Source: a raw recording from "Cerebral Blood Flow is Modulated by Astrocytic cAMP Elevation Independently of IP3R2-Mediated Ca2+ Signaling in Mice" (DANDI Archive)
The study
Astrocytes wrap the brain's blood vessels. The authors ask whether a rise in astrocyte cAMP changes vessel diameter, and whether calcium release through the IP3 receptor type 2 is needed. bPAC, a bacterial enzyme that makes cAMP under blue light, is expressed in mouse cortical astrocytes by AAV. Astrocyte cAMP, astrocyte calcium or labelled plasma is imaged.

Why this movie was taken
It is one of many recordings, from the comparison group for the bPAC mice; what these controls express in place of bPAC is not stated. Female C57BL/6j, 10 weeks, ketamine-xylazine anaesthesia; somatosensory cortex from above, one-photon macroscope. A red astrocyte calcium indicator brightens as calcium rises; vessels are dark and single cells are not resolved. Left: fluorescence, fixed contrast. Right: smoothed brightness change from the first 14 s (mid-grey none, white brighter, black dimmer; -20% to +20%). Blue light is on at 14.2-14.4 s; an even flash then is light leaking into the camera. The excerpt covers 0-89.4 s in 150 frames, about 0.6 s apart, each averaging three raw frames. Bleaching and motion are uncorrected; blood volume, movement and bleaching also alter brightness. Scale not recorded.

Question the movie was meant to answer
Does a 200 ms blue-light pulse alter the astrocyte calcium signal or the vessels in a control mouse, and if so when and where?

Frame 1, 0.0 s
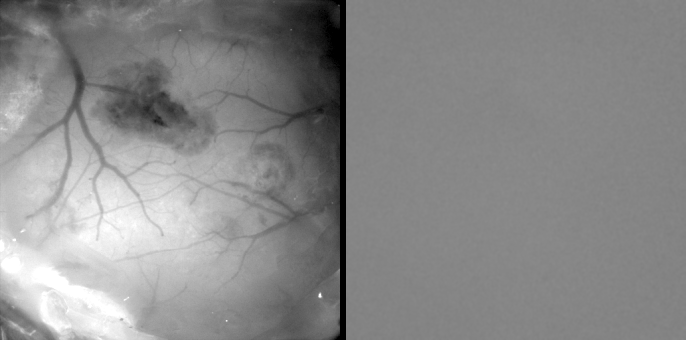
Astrocytes tile this somatosensory cortex and wrap its vessels with endfeet, so each cell touches both synapses and the vessel wall. Their calcium signals come largely from ER stores released through IP3 receptor type 2, usually after Gq-coupled receptors respond to transmitters such as noradrenaline; anaesthesia is known to dampen much of this activity (PMC8172593). Smooth muscle around arterioles sets vessel diameter, and astrocytes may influence it through substances released near the endfeet. In bPAC mice, blue light would raise astrocyte cAMP directly. This mouse is a comparison animal, so the pulse at 14.2 s tests what light does alone. That is a real possibility for the vessels: in naive mice under ketamine-xylazine, strong enough blue light relaxes arteriolar smooth muscle directly, without raising astrocyte calcium (PMC5290324).

For now the cortex is at rest. The indicator gives a broad glow pooled from many astrocytes, and the branching surface vessels stand out dark because blood lacks indicator and haemoglobin absorbs light. The change map sits smoothly about one percent above the baseline average, so no group of astrocytes stands out, although steady resting calcium cannot be read from it. The dark, irregular patch beside the large branching vessel is probably old blood or tissue damage, perhaps from virus injection, and its signal needs caution.

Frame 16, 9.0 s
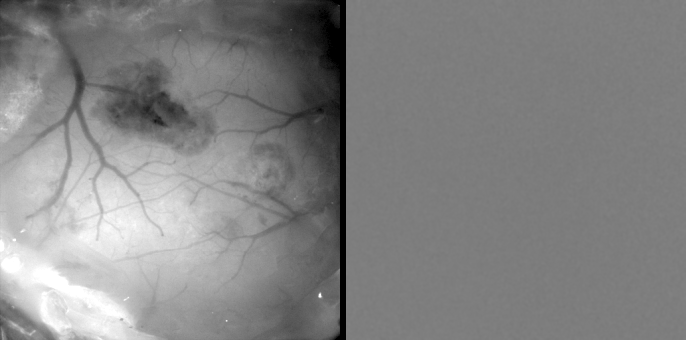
The cortex remains at rest before the pulse: no group of astrocytes shows a visible calcium rise or wave, and the surface vessels keep the same calibre and branching. The signal drifts down by about 1.3 percent over the nine seconds. The drift crosses astrocyte-rich cortex, vessels, the dark patch and the bright tissue at the margin, and is only a little larger in central cortex (1.8 percent) than at the margin (1.1 percent). A local fall in calcium or a change in one vessel would follow the cells or the vessel tree more sharply, so indicator bleaching, perhaps with some lamp drift, is more likely.

This quiet fits the known dampening of astrocyte calcium events by anaesthesia, although pooled light could hide small events in single processes or endfeet. Any response to the blue light must therefore stand out from this slow decline by its timing or its pattern.

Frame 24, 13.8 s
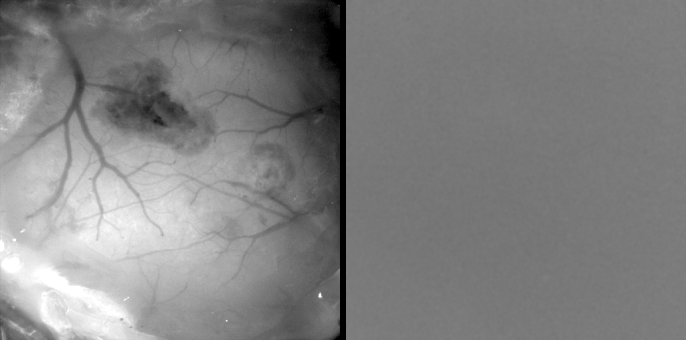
The astrocytes stay at rest up to the last moment before the pulse. No patch of cortex brightens, no calcium wave crosses the field, and the surface vessels keep their calibre as far as this magnification can show. The map is about half a percent darker than at 9 s. Central cortex has sunk slightly further (1.4 percent below baseline) than the dark patch, the large vessel and the margin (about 1 percent), so the drift is not quite uniform. Bleaching where indicator is plentiful would do this; lamp drift alone would not single out the cortex from the equally bright margin. A ripple of about 0.2 percent, with crests near 3.6, 8.4 and 12.6 s, runs through the baseline but is too small to assign to any structure.

This quiet interval means that no spontaneous astrocyte event large enough to see is already under way when the blue light arrives. A later rise could not then be the tail of an earlier one, although a chance spontaneous event after the pulse would still be possible in a single recording.

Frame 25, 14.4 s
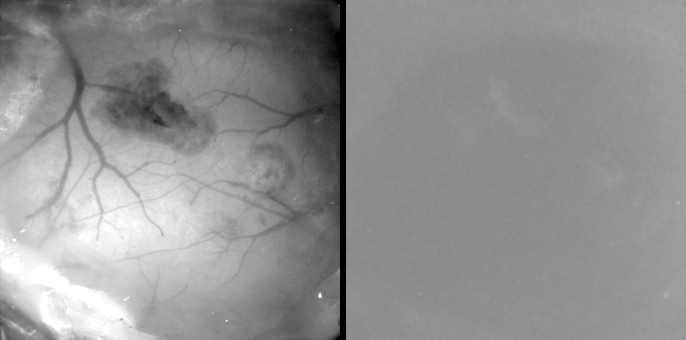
The blue pulse arrives now, and the cortex shows no response that can be separated from the light itself. The whole change map lifts by roughly 4 percent in a single step, over cortex, vessels and the non-cortical margin alike. A calcium rise should follow indicator-bearing astrocytes, and receptor-driven release from ER stores usually takes a second or more to build up. Light leaking into the camera therefore explains most of it.

The lift is slightly stronger at the dark patch, the ringed patch near the right-hand vessels, a few specks and the dim edges. Scattering tissue or a low baseline probably exaggerates the leak there, so these are not convincing astrocyte hot spots. Blue light can also transiently brighten some red calcium indicators without any calcium change.

The vessels keep their calibre, as expected so soon, since smooth muscle generally needs longer to change tone. A small, fast calcium response could be hidden under the flash.

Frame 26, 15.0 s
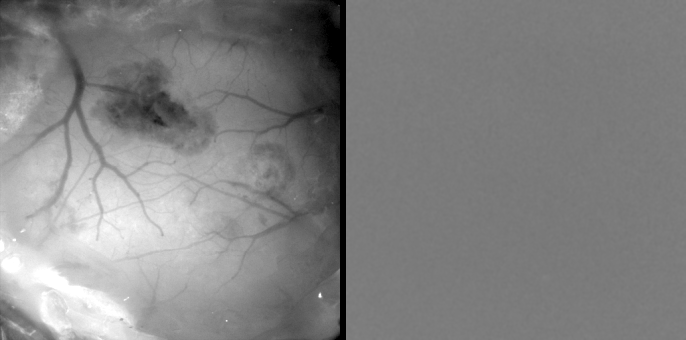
The cortex is back at its resting level within one frame of the pulse, so the blue light has left no lasting astrocyte calcium rise that this view can detect. The whole map falls back together to just under neutral, about where the slow decline had already brought it. The dark patch, the ringed patch and the specks lose their extra brightness too, which supports reading them as leaked light. A store-driven astrocyte calcium rise would normally outlast a 200 ms stimulus by seconds, and it should fade unevenly across cells. Blue-light brightening of the red indicator itself, if it occurred, did not visibly persist beyond the pulse.

The vessels show no change in calibre, and their branches leave no trace in the map, so blood volume has not visibly shifted. That does not yet settle the question, because slower astrocyte signalling and smooth muscle responses to heating or visual input could still follow over the coming seconds.

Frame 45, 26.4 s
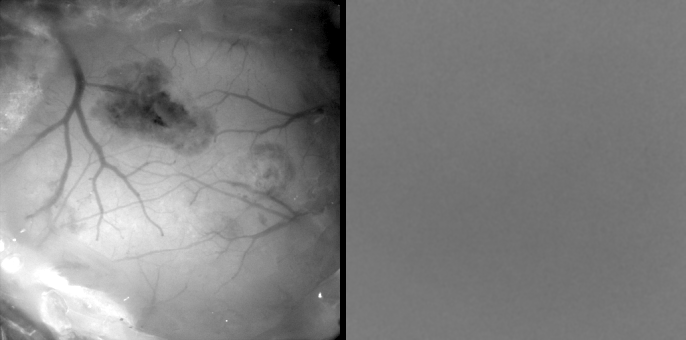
Twelve seconds after the pulse, the astrocytes have produced no visible calcium rise: no patch of cortex brightens and no wave spreads. This interval covers the seconds in which store release through IP3 receptors would usually appear, so blue light alone seems not to trigger a large response here.

The thin surface vessels, however, are fluctuating. The signal dips near 19.8 s, recovers by about 0.6 percent at 22.8 to 23.4 s and sinks again by 26.4 s, a rhythm of roughly five seconds that is stronger than the ripple before the pulse. It is largest in the cortex around the large branching vessel, and it traces several thin branches, probably arterioles, which brighten and dim by 0.1 to 0.3 percent more than their surroundings. Lamp flicker would not pick out vessels, so small swings in arteriolar tone or blood content are likelier, with less blood giving a brighter signal; heartbeat or breathing sampled too slowly could also contribute. The rhythm was already faintly present before the pulse, so light need not have caused it.

Beneath this, central cortex sinks to about 2 percent below baseline and the upper margin to 1 percent, which fits continued bleaching. The larger vessels keep their width to within about one percent, and the thin branches darken only briefly within the rhythm, so no sustained dilation has followed the pulse.

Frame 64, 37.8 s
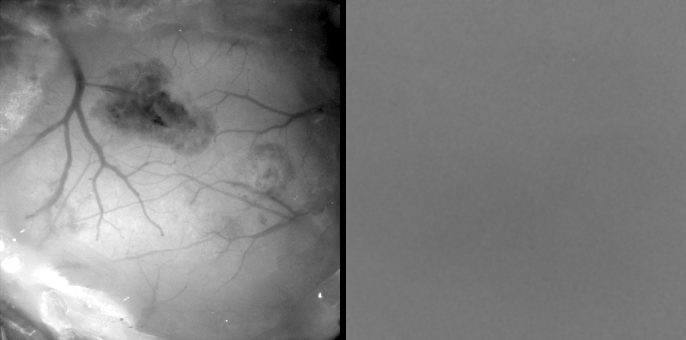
Twenty-three seconds after the pulse, the astrocytes still show no calcium rise or spreading wave, so a delayed response large enough for this view to detect has not appeared. Known astrocyte calcium responses to arousal or transmitter release generally begin within seconds, so light-triggered release becomes less likely as this quiet continues.

The vascular rhythm goes on but weakens: the signal crests at 28.2 s, about 0.8 percent above the trough at 26.4 s, then only faintly near 33 s, and is rising again at 37.8 s. As before, it is strongest in the cortex fed by the thin branches rather than at the margin, which favours arteriolar blood content over the lamp. In other mice, slow oscillations of arterial tone are seen under anaesthesia at 0.06 to 0.2 cycles per second (PMC12285523), and this one lies at the fast end of that range.

Central and lower cortex continue to dim most, by about 2.5 percent against 1 percent at the upper margin. The dark patch dims less than central cortex, as it has done faintly since before the pulse. The larger surface vessels keep their width, so the pulse has caused no sustained dilation or constriction that this view can measure.

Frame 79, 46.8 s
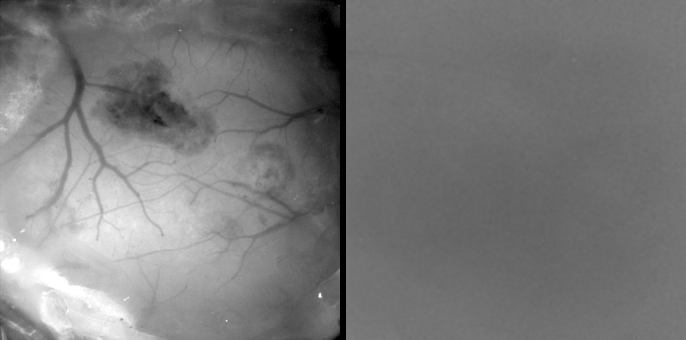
Thirty-two seconds after the pulse, the astrocytes still show no calcium rise or spreading wave, and the larger vessels keep their calibre. The slow rhythm in the thin, probably arteriolar branches continues: the cortex dims to about 41 s, recovers by about half a percent at 43 to 44 s, then dims again to about one percent below its level at 37.8 s. Each swing is strongest around the thin branches, so arterial blood content probably drives it, on top of bleaching that is deepest in central cortex.

The dark patch and the trunk of the large vessel have now lost roughly 2.5 percent, against 4 percent in central cortex. Both are dim, so a constant background makes up more of their light and shrinks any percentage change; the sparing therefore need not mean that the tissue there behaves differently. The bright tissue at the margin also dims less, which a constant background cannot explain, so the extra loss does belong to indicator-bearing cortex.

A thin dark line in the upper cortex follows no vessel. The vessel pattern has not moved measurably, so displaced tissue is unlikely, and the line probably lies in the window or the optics.

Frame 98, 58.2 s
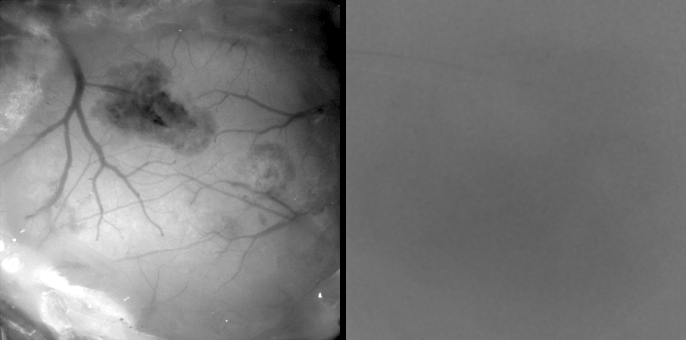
Forty-four seconds after the pulse, the astrocytes still show no calcium rise or wave, and the surface vessels keep their width. The slow dimming continues, with a brief lightening at 48.6 s that is another crest of the arteriolar rhythm, and central cortex is now almost 5 percent below baseline.

The large branching vessel, probably a vein, has become a very faint pale tree in the map, losing one or two tenths of a percent less than the cortex beside it. With its width steady, this is unlikely to be constriction. Blood carries no indicator, so more of the light over the vessel is background that does not bleach, and the same reasoning covers the weaker dimming over the dark patch. Slightly less blood in the vessel could look similar.

The thin dark line in upper cortex has strengthened, with a separate pale line beside it. Vessels in the same area stay in register to a few hundredths of a picture element, so neither line marks moving tissue or a vessel changing diameter; an edge or reflection in the window is likelier.

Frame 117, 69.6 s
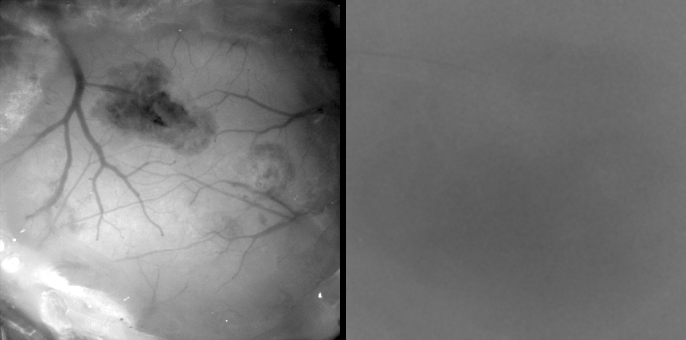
Fifty-five seconds after the pulse, the astrocytes still show no calcium rise or spreading wave. The larger vessels keep their width to within about one percent, so no delayed dilation or constriction has appeared at this resolution. Their faint pale outline in the map persists, only one or two tenths of a percent above neighbouring cortex, as expected where less of the light comes from bleaching indicator.

The diffuse dimming deepens by about half a percent, mainly in central and lower cortex. Central cortex has lost 5.5 percent, against about 3 percent in the bright tissue at the lower margin and 2 percent at the upper margin. The two brightest areas lose such different fractions that lamp drift alone cannot be the cause, and something in the cortex contributes: indicator bleaching, slowly rising capillary blood volume or slightly falling astrocyte calcium. The course, begun before the pulse and slower now than at the start, fits bleaching best. The five-second arteriolar rhythm on top of it has become smaller.

The line in upper cortex and its paler neighbour persist while the vessels stay in place, so they remain unlikely to be biological.

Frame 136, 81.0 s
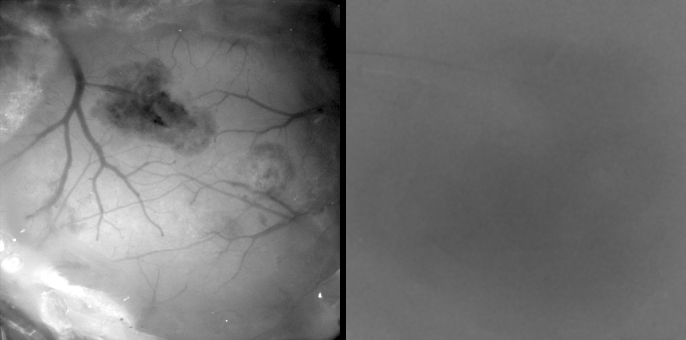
Sixty-seven seconds after the pulse, the astrocytes still show no calcium rise or wave, and the larger surface vessels keep their width, their pale outline in the map hardly stronger than before. A late response to blue light, large enough to detect here, is therefore increasingly unlikely.

The cortex dims by a little over half a percent more. The dark patch remains spared, and the centre of the ringed patch near the right-hand vessels is also slightly paler than its surroundings, by roughly half a percent. The ringed patch is about as bright as the cortex around it, so a low baseline does not explain its weaker loss as it may for the dark patch. If it holds fewer indicator-bearing astrocytes and more autofluorescence, its light would bleach less. Slow bleaching is still likeliest for the cortex as a whole, but blood volume and resting calcium remain unseparated.

The arteriolar rhythm is now close to its weak level before the pulse. The thin line in upper cortex has strengthened slightly without any movement of the vessels, so it says nothing about vascular tone.

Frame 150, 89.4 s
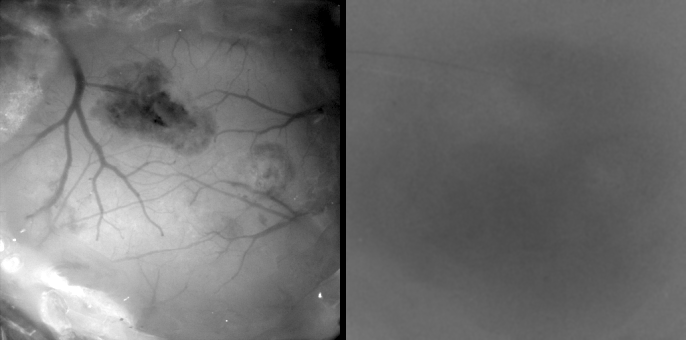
Seventy-five seconds after the pulse, the astrocytes have still shown no visible calcium rise or wave, and the larger surface vessels have kept their width to within about one percent. Within this view, the only change clearly timed to the blue light was the brief flash at 14.4 s, best explained by leakage.

The slow dimming deepens slightly, mostly after 84 s and by no more than about one percent. Central cortex now sits almost 8 percent below baseline, and the upper margin less than half as far. The dark patch, the centre of the ringed patch and the large vessel remain slightly paler than their surroundings, as expected where less of the light comes from indicator. Bleaching is still likeliest, with blood volume or resting calcium possibly contributing.

In this control mouse, light alone therefore produced no large astrocyte response and no sustained change in the surface vessels. The thin branches did fluctuate with a five-second rhythm that was strongest in the first 15 s after the pulse, and one recording cannot show whether that timing was chance. Small endfoot events or slight arteriole changes could also escape detection.

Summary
Astrocytes tile the cortex and wrap its vessels with endfeet. Their calcium comes largely from IP3-receptor stores, and they may influence the smooth muscle that sets arteriole diameter. From 0 to 13.8 s this anaesthetised cortex was quiet: no calcium rise or wave appeared, vessel calibre held, and the signal drifted down by about 2 percent. At 14.4 s the whole map rose by roughly 4 percent, including non-cortical margin, then fell back by 15.0 s. That is best explained by leaked blue light, since store-driven calcium would normally last longer and follow the astrocytes.

Over the next 75 s no region showed a visible calcium rise. Thin surface branches, probably arterioles, and the cortex around them fluctuated with a period near five seconds, by up to 0.8 percent across the field, most strongly from 15 to 29 s and fading later. The signal meanwhile sank to almost 8 percent below baseline in central cortex by 89.4 s, more than twice the fall at the upper margin. Indicator bleaching probably dominates, though rising blood volume or falling resting calcium could contribute. The large vessels kept their width and became only a faint pale tree in the map, as expected where less of the light comes from indicator. A line in upper cortex probably lies in the window or optics, since the vessels beneath it did not move.

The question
The movie answers this partly. The blue pulse produced no visible astrocyte calcium response in this mouse, at any time or place within 75 s. Two bPAC mice recorded in the same way, given a longer 1 s pulse, brightened by about 19 and 43 percent across the field within 3 to 4 s, so a response of that size would have been obvious here. Two other control mice given 200 ms also showed only the flash and slow dimming.

No sustained vessel change followed either: large vessels held their width to within about one percent, and thin branches showed no lasting darkening. That matters because blue light can relax arteriolar smooth muscle in naive mice under ketamine-xylazine (PMC5290324); the light energy here is not stated and may have been below that threshold. The stronger arteriolar rhythm after the pulse is the one possible vascular effect, but it was faintly present before and did not grow in the other two controls. A brief response under the flash, small endfoot events, slight arteriole changes, or a weak, slow calcium fall hidden in the dimming remain possible. One recording cannot speak for the group.

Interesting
1. The five-second rhythm traced thin branches but not the large vessel, so it probably reflects arteriolar tone or blood content rather than the lamp. Heartbeat or breathing sampled too slowly could mimic it. I am fairly sure of the vessel pattern, less of its cause, and unsure of any link to the pulse. Faster imaging of labelled plasma with pulse and breathing records, and repeated trials with and without light, would test it.

2. The dark patch and the centre of the ringed patch dimmed less than nearby cortex. For the dark patch, a constant background under a dim signal could explain it. The ringed patch is as bright as its surroundings, so it may hold fewer indicator-bearing astrocytes. I am fairly sure of the difference, but not of the cause. Histology for the indicator, GFAP and old blood would test it.

3. No spontaneous astrocyte calcium event was visible in 89 s. Ketamine-xylazine may be suppressing them, or pooling may hide small ones. The absence at this scale is fairly secure, its cause is not. Awake recordings in the same mouse, two-photon imaging of endfeet, and an air puff as a positive control would help.

